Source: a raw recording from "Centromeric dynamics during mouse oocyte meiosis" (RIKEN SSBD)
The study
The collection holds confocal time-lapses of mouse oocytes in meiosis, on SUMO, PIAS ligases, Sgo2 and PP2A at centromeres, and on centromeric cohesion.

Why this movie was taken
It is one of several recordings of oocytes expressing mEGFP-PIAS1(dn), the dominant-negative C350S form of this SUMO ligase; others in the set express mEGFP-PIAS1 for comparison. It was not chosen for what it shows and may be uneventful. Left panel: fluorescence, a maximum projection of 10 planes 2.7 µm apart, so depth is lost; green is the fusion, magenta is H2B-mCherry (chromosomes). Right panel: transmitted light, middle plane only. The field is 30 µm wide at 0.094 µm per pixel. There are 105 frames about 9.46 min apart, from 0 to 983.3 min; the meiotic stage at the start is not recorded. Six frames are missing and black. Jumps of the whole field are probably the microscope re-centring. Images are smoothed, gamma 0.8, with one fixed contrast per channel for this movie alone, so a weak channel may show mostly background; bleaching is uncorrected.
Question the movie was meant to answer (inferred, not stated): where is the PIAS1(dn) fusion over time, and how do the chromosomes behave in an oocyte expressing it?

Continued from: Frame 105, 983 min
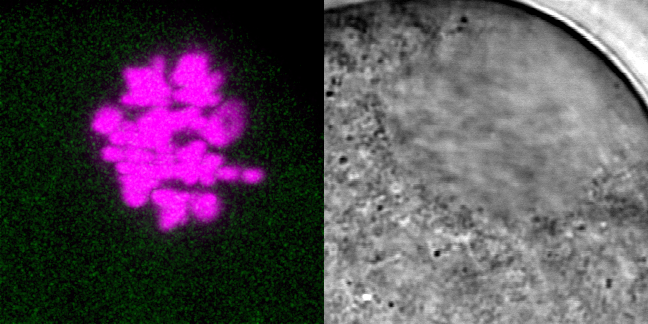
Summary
This oocyte releases its nuclear contents, condenses its bivalents and tries to biorient them on a spindle without centrosomes. At 0 min the intact envelope held mEGFP-PIAS1(dn) in the nucleoplasm. Chromatin gathered from about 38 min, and the envelope lost its barrier function between 66 and 76 min. The fusion then fell to near background by 95 min, as expected from dilution into the much larger cytoplasm. Its faint cytoplasmic signal was lowest around 270–330 min and rose about threefold by 633 min, probably as more fusion was made.

Bivalents first stayed clustered, then individualised from about 274 to 340 min. By 369 min many were slender, parallel rods, probably under tension on a bipolar spindle. Congression was repeatedly gained and lost: bivalents strayed by 425 min, were recovered by 511 min and loosened again by 747 min. The rods and fibre-like streaks turned little until 567 min, then through about 180° by 766 min, before the axis settled. Meanwhile the set moved about 4–5 µm closer to the cortex between 633 and 813 min. At 983 min, about 15 hours after envelope breakdown, the bivalents were partly gathered, without a plate, anaphase I or visible polar body. Checkpoint activity probably holds separase off; in other mouse oocytes a single bivalent can keep the checkpoint active (PMC3220673).

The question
The movie answers this partly. PIAS1(dn) is clearly nuclear before envelope breakdown (0–66 min), weaker over the nucleolus-like body and not enriched on chromatin. From 95 min it is cytoplasmic, and its signal over the chromosomes never exceeds that around them. In three oocytes with wild-type PIAS1, the fusion followed chromatin in the nucleus and became brighter on the chromosomes than around them, so such enrichment would probably have been seen here. A weak centromeric pool could still be hidden, and expression levels cannot be compared, because contrast is set for each movie.

Chromosomes condense, individualise and appear to come under tension, but align poorly and do not segregate (312, 425, 681 and 983 min). Persistent ring-shaped bodies argue against widespread loss of arm cohesion; individual early separations cannot be excluded. The failure cannot be assigned to PIAS1(dn): two other PIAS1(dn) oocytes entered anaphase I about 6.5–7 hours after envelope breakdown, while only one of three wild-type PIAS1 oocytes divided. Oocyte variation, expression level or imaging stress may matter; DNA damage can cause a checkpoint-dependent meiosis I arrest in mouse oocytes (PMC4659839).

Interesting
1. Bivalents strayed and returned (425–511 min), and still shifted after the axis settled (813–983 min). Kinetochore attachments may be unstable or over-corrected. Confidence is high for the movement, low for the cause. Test with cold-stable microtubules, Mad2 and Aurora B/C staining, and checkpoint inhibition, against wild-type PIAS1 and uninjected oocytes.

2. The axis swung by roughly 85–90° between 681 and 747 min while a ring-shaped bivalent kept its side of the set. Poles may be reorganising or the spindle poorly anchored, or it may have tumbled in depth. Confidence is moderate to high that it reoriented, low for how. Test by imaging tubulin and pole markers in 3D, with and without actin inhibition.

3. The nearest chromosome came from about 9 µm off the visible cell edge at 681 min to about 3 µm by 813 min, then stayed at 3–4 µm to 983 min. Spindle positioning may therefore proceed without chromosome alignment. Confidence is moderate, because the projection and single transmitted plane hide true distance. Test by tracking the spindle and cortex in 3D while disrupting actin or Formin-2.

